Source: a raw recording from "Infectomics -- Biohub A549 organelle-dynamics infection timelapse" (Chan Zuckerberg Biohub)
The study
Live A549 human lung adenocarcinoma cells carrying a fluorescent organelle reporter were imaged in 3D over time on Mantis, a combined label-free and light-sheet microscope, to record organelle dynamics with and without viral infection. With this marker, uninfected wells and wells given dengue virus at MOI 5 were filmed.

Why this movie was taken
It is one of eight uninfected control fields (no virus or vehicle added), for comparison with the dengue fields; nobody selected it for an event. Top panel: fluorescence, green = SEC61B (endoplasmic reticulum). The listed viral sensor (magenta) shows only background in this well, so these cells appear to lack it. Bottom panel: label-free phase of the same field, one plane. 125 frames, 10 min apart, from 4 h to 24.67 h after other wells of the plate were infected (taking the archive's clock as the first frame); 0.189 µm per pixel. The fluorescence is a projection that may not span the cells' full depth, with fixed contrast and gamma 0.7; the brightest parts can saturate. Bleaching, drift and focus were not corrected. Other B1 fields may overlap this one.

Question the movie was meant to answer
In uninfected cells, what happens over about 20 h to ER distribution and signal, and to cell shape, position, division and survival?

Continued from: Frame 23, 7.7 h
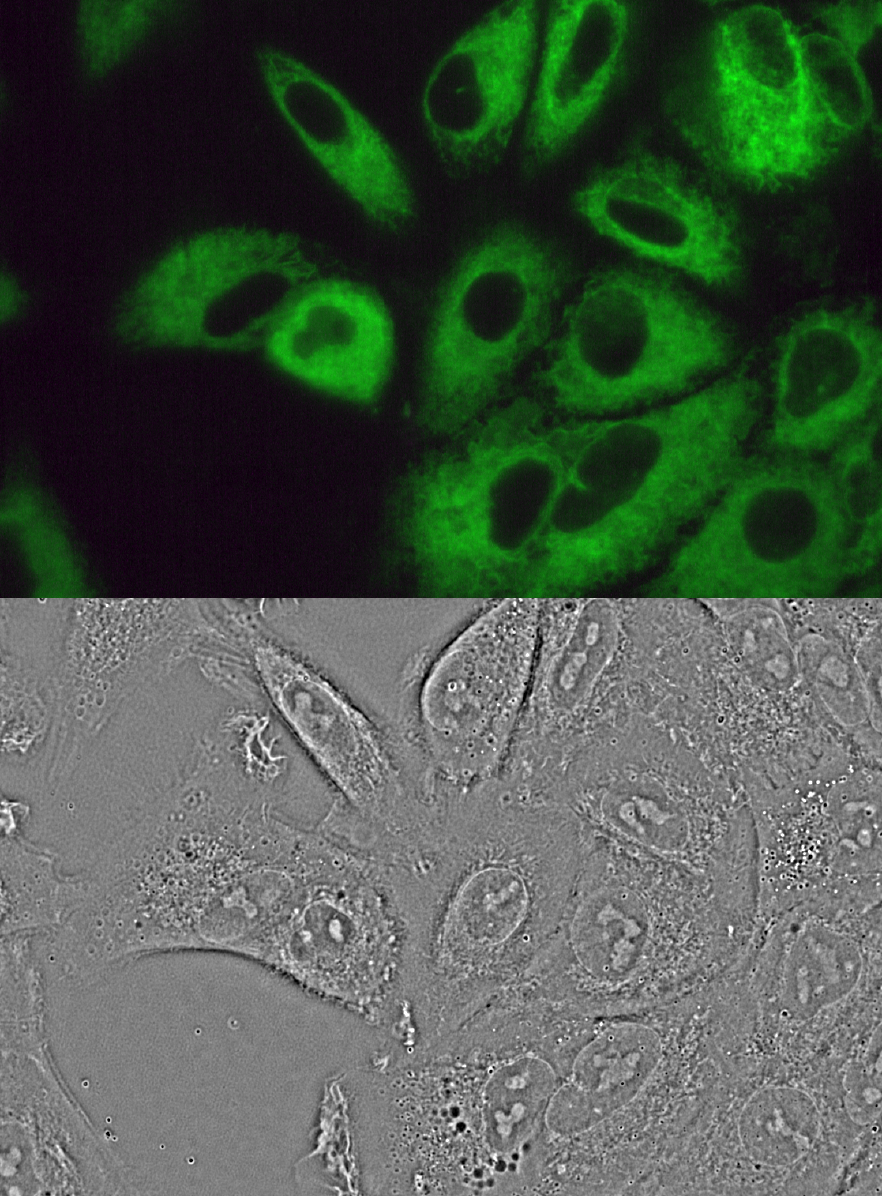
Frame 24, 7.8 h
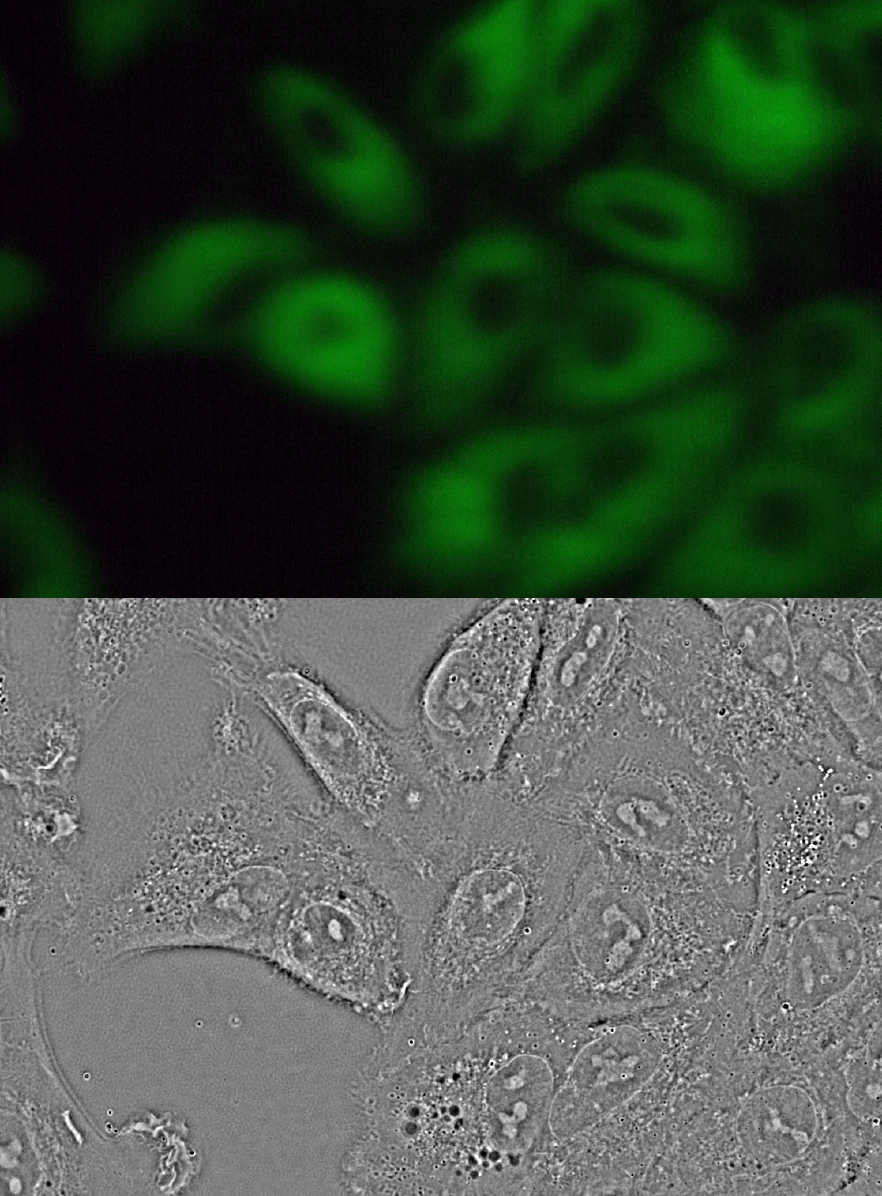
The ER itself probably changed little. SEC61B loses its tubules and sharp nuclear rims in every cell within one frame, while phase still shows clear nuclear outlines and nucleoli, so light-sheet defocus explains both the blur and the dimming. Neither ER collapse nor reporter loss can be inferred, and the clefted nucleus cannot be checked in this channel.

The spindle-shaped cell keeps moving toward its neighbour: its nucleus advances about 2–3 µm while its rear is drawn in, leaving strands behind. This fits rear contraction pulling against lingering adhesions.

Around the gap, ruffling switches sites within 10 minutes. The granule-bearing cell's tall ruffle gives way to a flat, granular margin, while a cell across the gap raises a curled ruffle and others appear at the gap's far upper side. The folded structure near the spindle-shaped cell also disappears, consistent with a transient ruffle. Nucleoli persist and no visible cell rounds up or dies.

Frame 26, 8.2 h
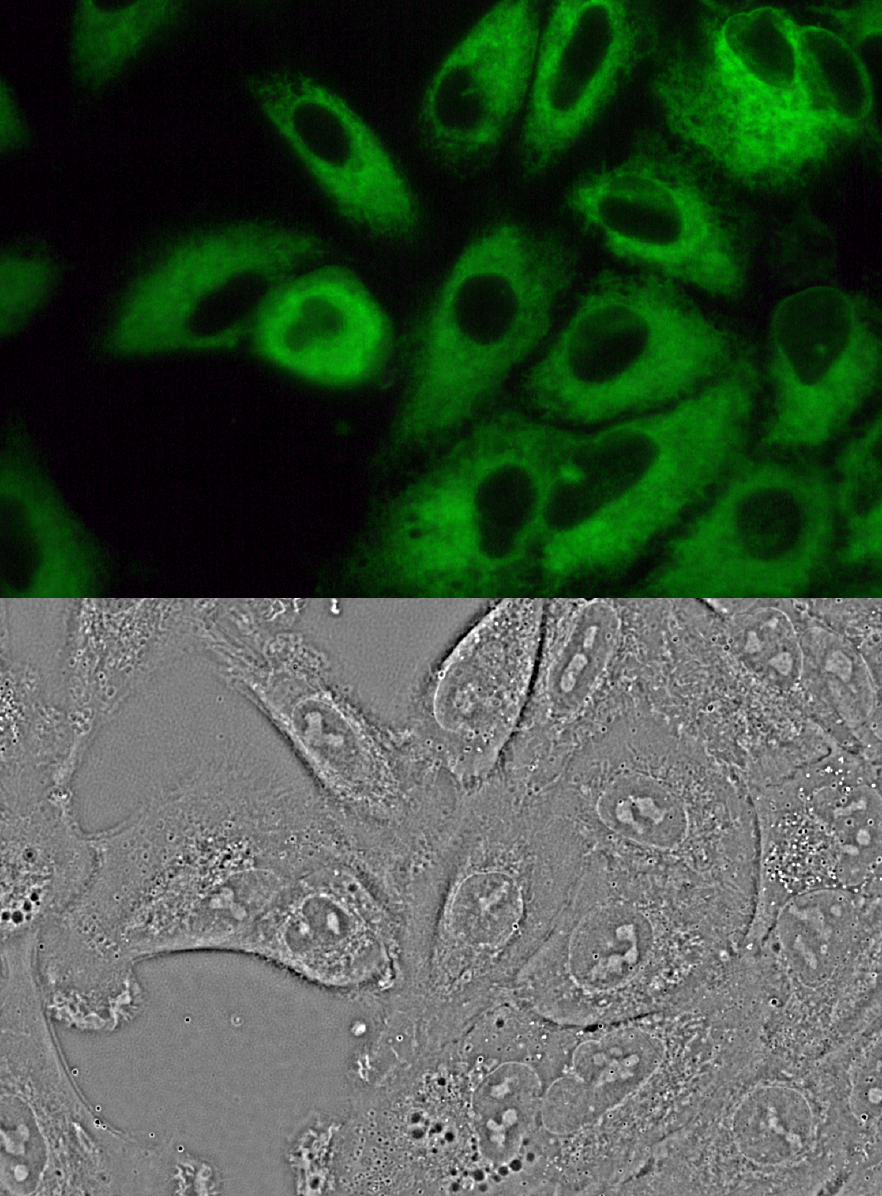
The ER's tubules and nuclear rims are back in every cell by 8.0 h, too uniformly for real reassembly, which confirms that the 7.8 h blur was defocus. The clefted nucleus in the lower island still carries its notch and bright SEC61B fold, more than three hours after the fold became clear, so this envelope shape is long-lived.

The upper gap-facing cell now commits to spreading. Its lamella advances through 8.0 h and by 8.2 h meets the cells across the gap, splitting the bare space in two, and a ruffle appears along its lower front corner. Dense ER stays about 10 µm behind, as expected if actin drives the advance. Its lower partner draws in its trailing corner: its ER goes from wedge-shaped to rounded by 8.2 h. The nucleus is indented but keeps its nucleoli, so contraction fits better than mitosis.

The spindle-shaped cell's nucleus barely moves, so its migration has paused. The granule-bearing cell raises new ruffles. No visible cell divides or dies.

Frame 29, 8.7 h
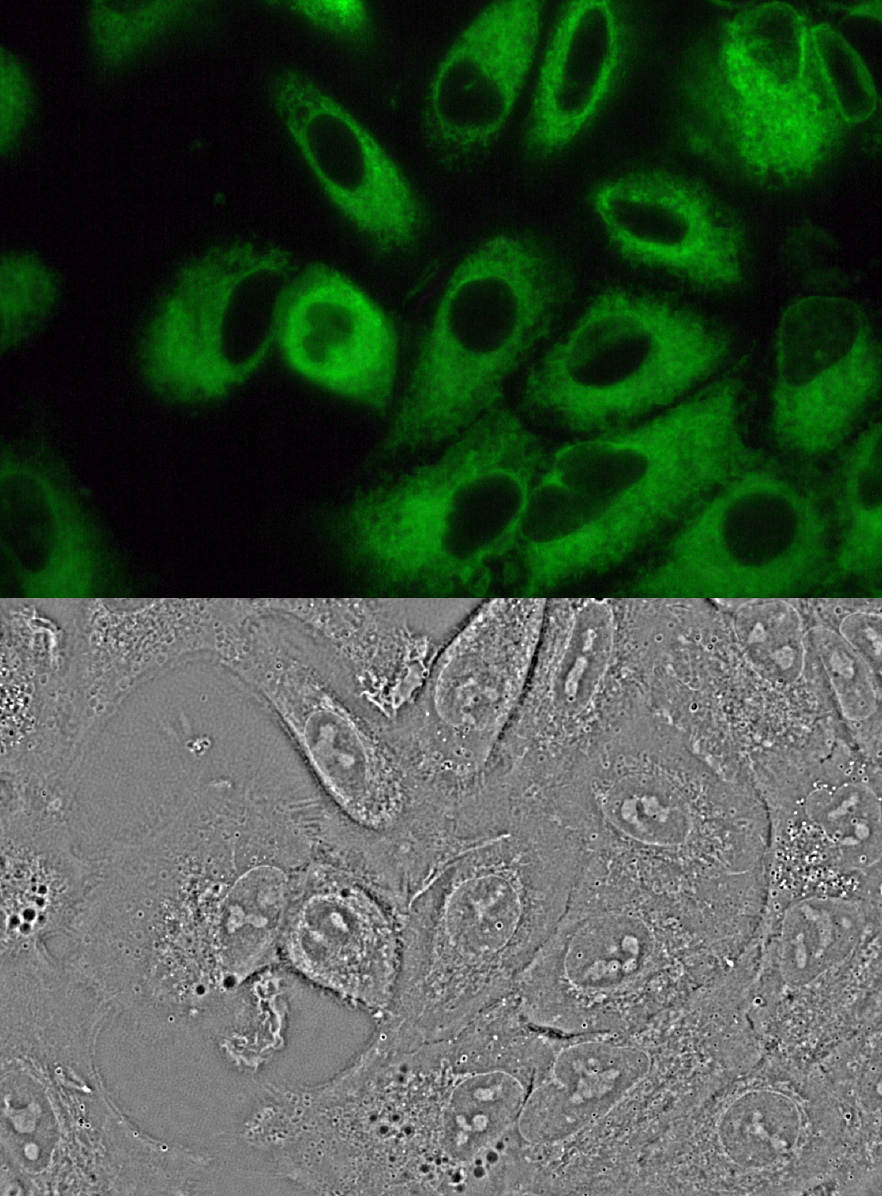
The upper gap-facing cell turns away from its new contact and reorganises toward the remaining lower gap. Its ruffle works along the gap-side edge toward its own cell body at about 1 µm/min, a travelling zone of actin protrusion rather than whole-cell movement. Meanwhile its nucleus swings upright, and its ER draws back about 6 µm on the contact side into a compact fan, while a thin lamella stays spread there. Contact may have triggered this, as in contact inhibition of locomotion, but spontaneous repolarisation fits too.

The granule-bearing cell flattens its ruffle into a granular margin that narrows the gap, and its notched nucleus becomes a smooth oval by 8.5 h, again suggesting elastic recovery.

At the top, ruffles enter by 8.5 h and SEC61B-rich cytoplasm by 8.7 h, probably one immigrating cell with actin leading ER. The spindle-shaped cell resumes its advance, its nucleus moving about 4 µm as its rear shortens. The rounded lower partner keeps its indented nucleus and nucleoli, and no visible cell divides or dies.

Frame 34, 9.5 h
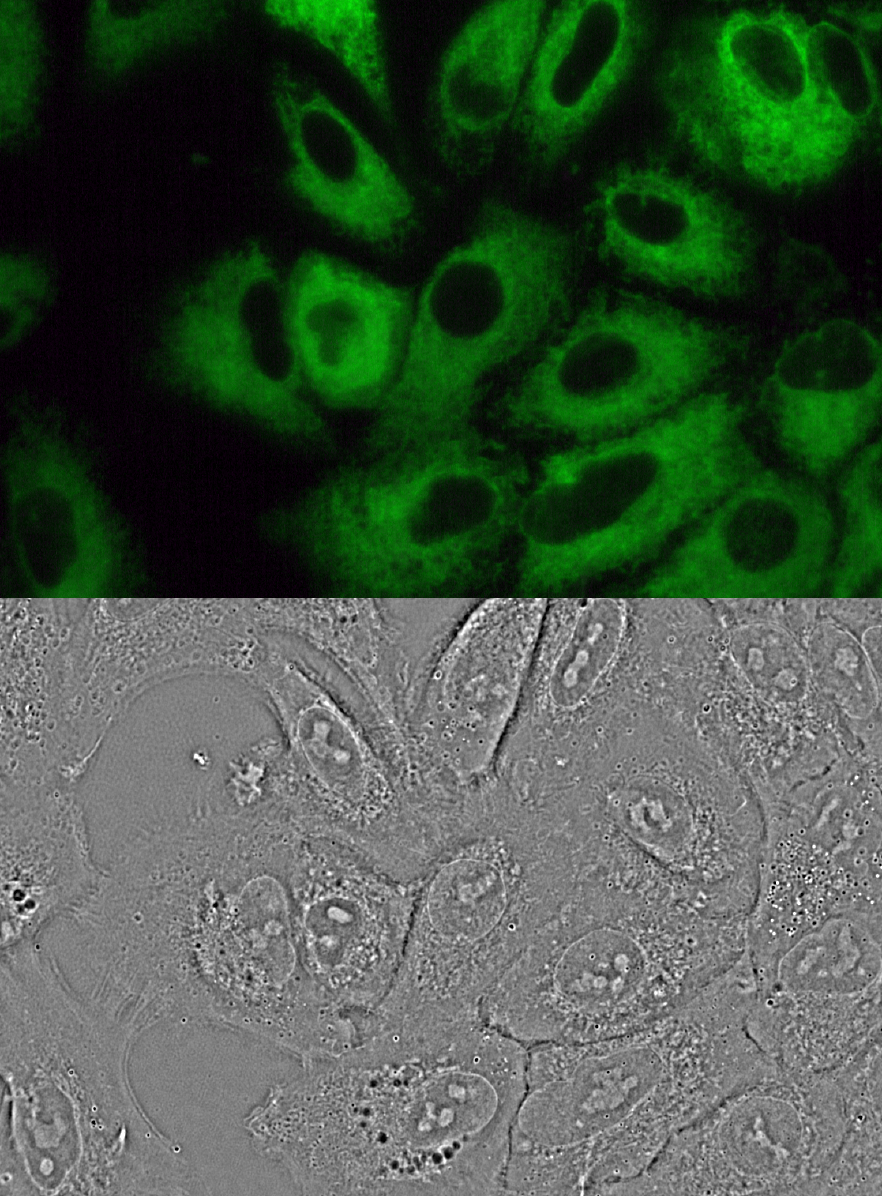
The upper gap-facing cell turns its travelling ruffle into spread territory. The ruffle moves beneath its lower partner, shrinks by 9.0 h and gives way to a flat lamella by 9.2 h. SEC61B-rich cytoplasm follows, forming a taper under the partner that reaches roughly 15 µm beyond the old ER fan by 9.5 h. Here the ER genuinely advances, probably carried with the cytoplasm and extended along microtubules.

The lower partner re-spreads from round to polygonal and meets the central cell along a straighter border. Its nucleus stays indented with nucleoli, so the rounding was reversible contraction, not mitosis.

The granule-bearing cell also pushes ER gapward behind a ruffled tip, as its nucleus reorients. At the top, an ER-rich taper now extends beside the spindle-shaped cell, supporting immigration. That spindle cell stalls and ruffles toward the gap from about 9.2 h.

The clefted nucleus has a shallower notch, though its bright SEC61B patch remains, so this long-lived fold is at least partly deformable. No visible cell divides or dies.

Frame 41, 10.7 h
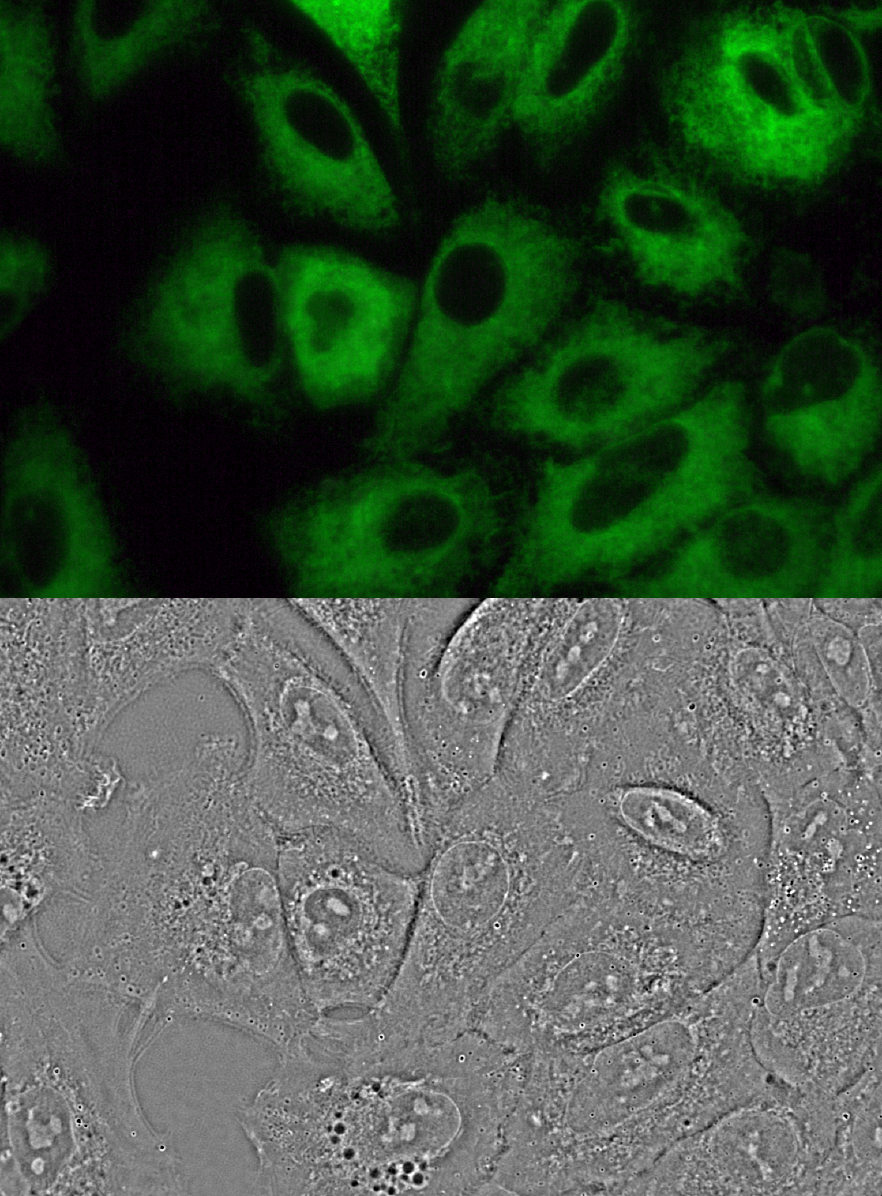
The upper gap-facing cell reverses polarity from the lower bare patch to the upper one. Its ER taper beneath the partner largely withdraws by about 10.3 h, so the earlier advance was temporary. The ER is now a rounded fan shifted a few micrometres toward the upper patch, where ruffling at 10.3 h precedes a flat margin that narrows the opening. The partner holds a polygonal shape with straight borders, probably under tension from its neighbours.

The spindle-shaped cell backs up and broadens: its nucleus retreats about 4 µm, while the ER-rich immigrant pushes a fibrous taper along its flank. Contact may drive this.

On the island's inner side, one nucleus narrows into a sharply outlined lens as its ER compacts. Its SEC61B rim and nucleoli persist, favouring local contraction over mitosis.

The clefted nucleus loses its bright SEC61B patch by 9.8 h and stays a smooth oval, so the fold was long-lived but reversible. No visible cell divides or dies.

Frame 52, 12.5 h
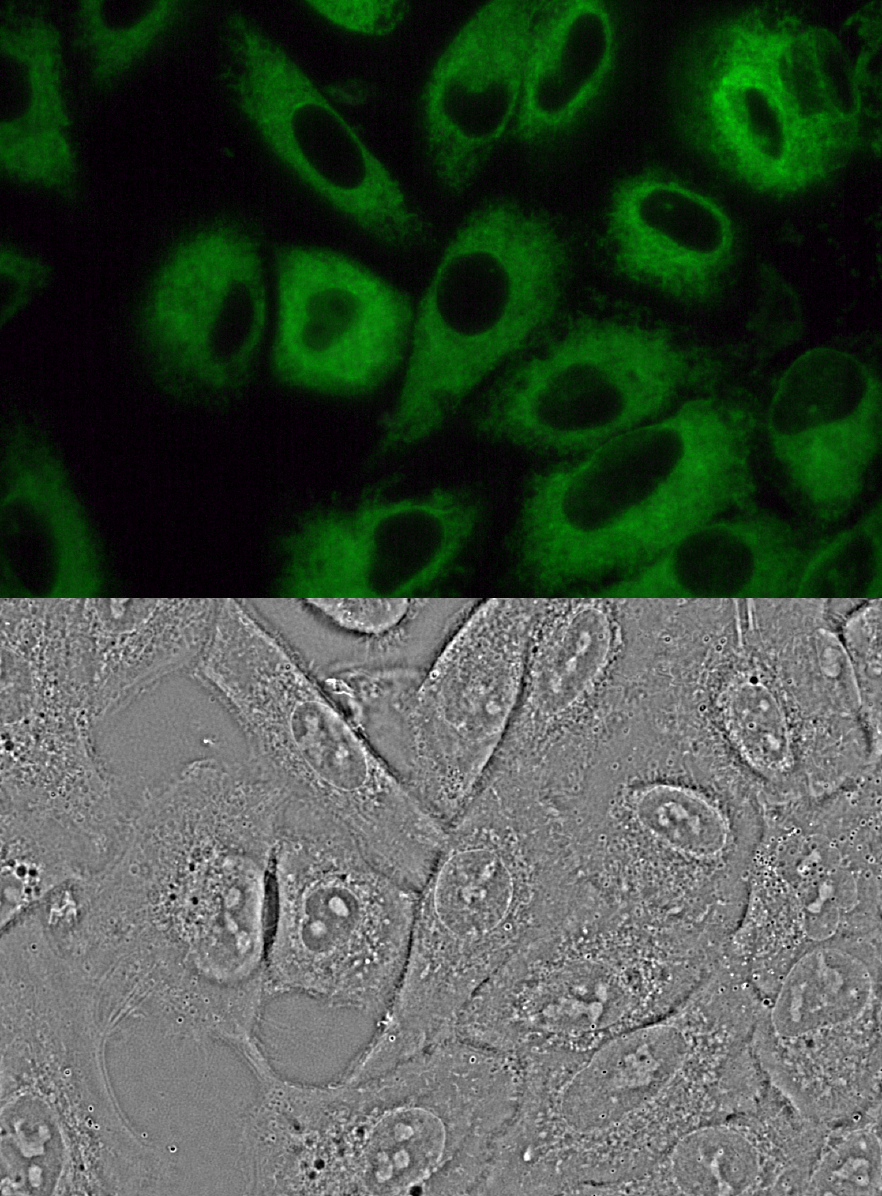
The island is losing cohesion around the gap-facing pair, probably because contractile tension outpaces adhesion. From about 11 h a dark cleft develops between the pair, while the upper cell's nucleus and ER shift about 3–4 µm away. A slit beneath the partner widens by 11.7 h into a round opening, about 18 µm across by 12.5 h. Its smooth, concave margins suggest lamellae pulled taut between anchored corners, although the partner's dense ER retreats only slightly.

At the top, the ER-rich immigrant pulls its taper out of the field within 10 minutes, between 11.8 and 12.0 h, and shows a thick, rounded margin at the field's edge by 12.5 h. The spindle-shaped cell then lies along a freed flank, slimmer and longer, its nucleus about 4–5 µm forward again, with a transient ruffle beside it at 12.2–12.5 h.

The inner lens-shaped nucleus widens into an oval with nucleoli and a continuous SEC61B rim, confirming reversible compression rather than mitosis. In the cell below it, an ER-free hole appears by 11.0 h, shrinks, and is gone by 12.5 h, probably a transient vacuole. No visible cell divides or dies.

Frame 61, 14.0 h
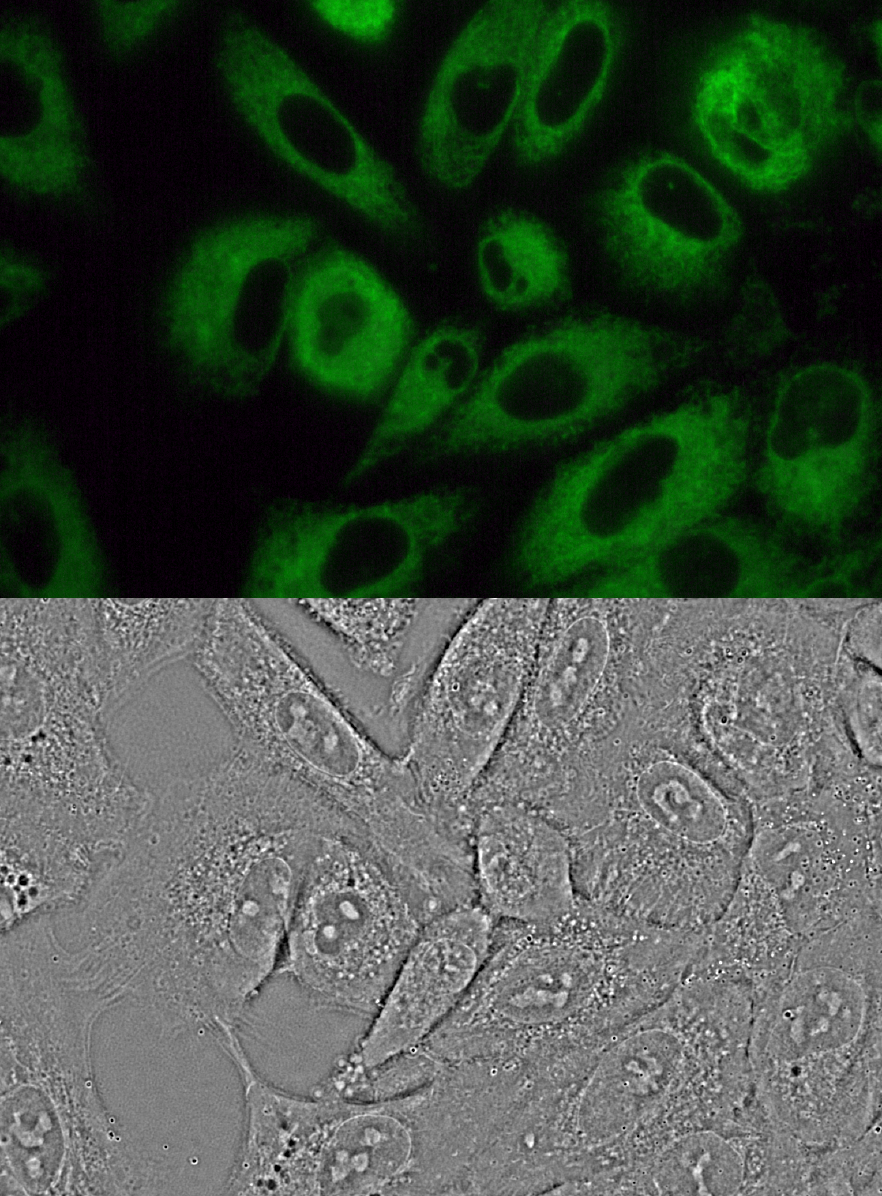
The central cell divides, the first mitosis followed in full here, and its ER is remodelled but not lost. Its SEC61B rim is still smooth at 13.0 h, although the phase outline has faded. By 13.2 h the rim is gone, ER strands cross the nuclear area and the cell rounds up, so the envelope has opened; at 13.3 h an irregular ER-free core marks the probable chromosome and spindle region. A furrow pinches the cell into two lobes by 13.5 h, with retraction fibres marking the old footprint. Two daughters are distinct by 13.7 h, and each inherits ER.

By 14.0 h the daughters flatten, and SEC61B encloses lobed nuclei with bright inner strands, as expected while ER membrane rebuilds envelopes around chromatin. The lower daughter sends an ER-filled taper along the parent's former tail, probably guided by retained adhesions.

A cell mostly outside the field, beside the bright upper-island cell, probably divides first: it rounds and blebs at 12.7–12.8 h and becomes two rounded bodies by 13.0 h, with SEC61B rings soon after.

The gap-facing pair's cleft largely closes by 14.0 h, although the opening below persists. The ER-rich immigrant stays compact at the top edge. No visible cell dies.

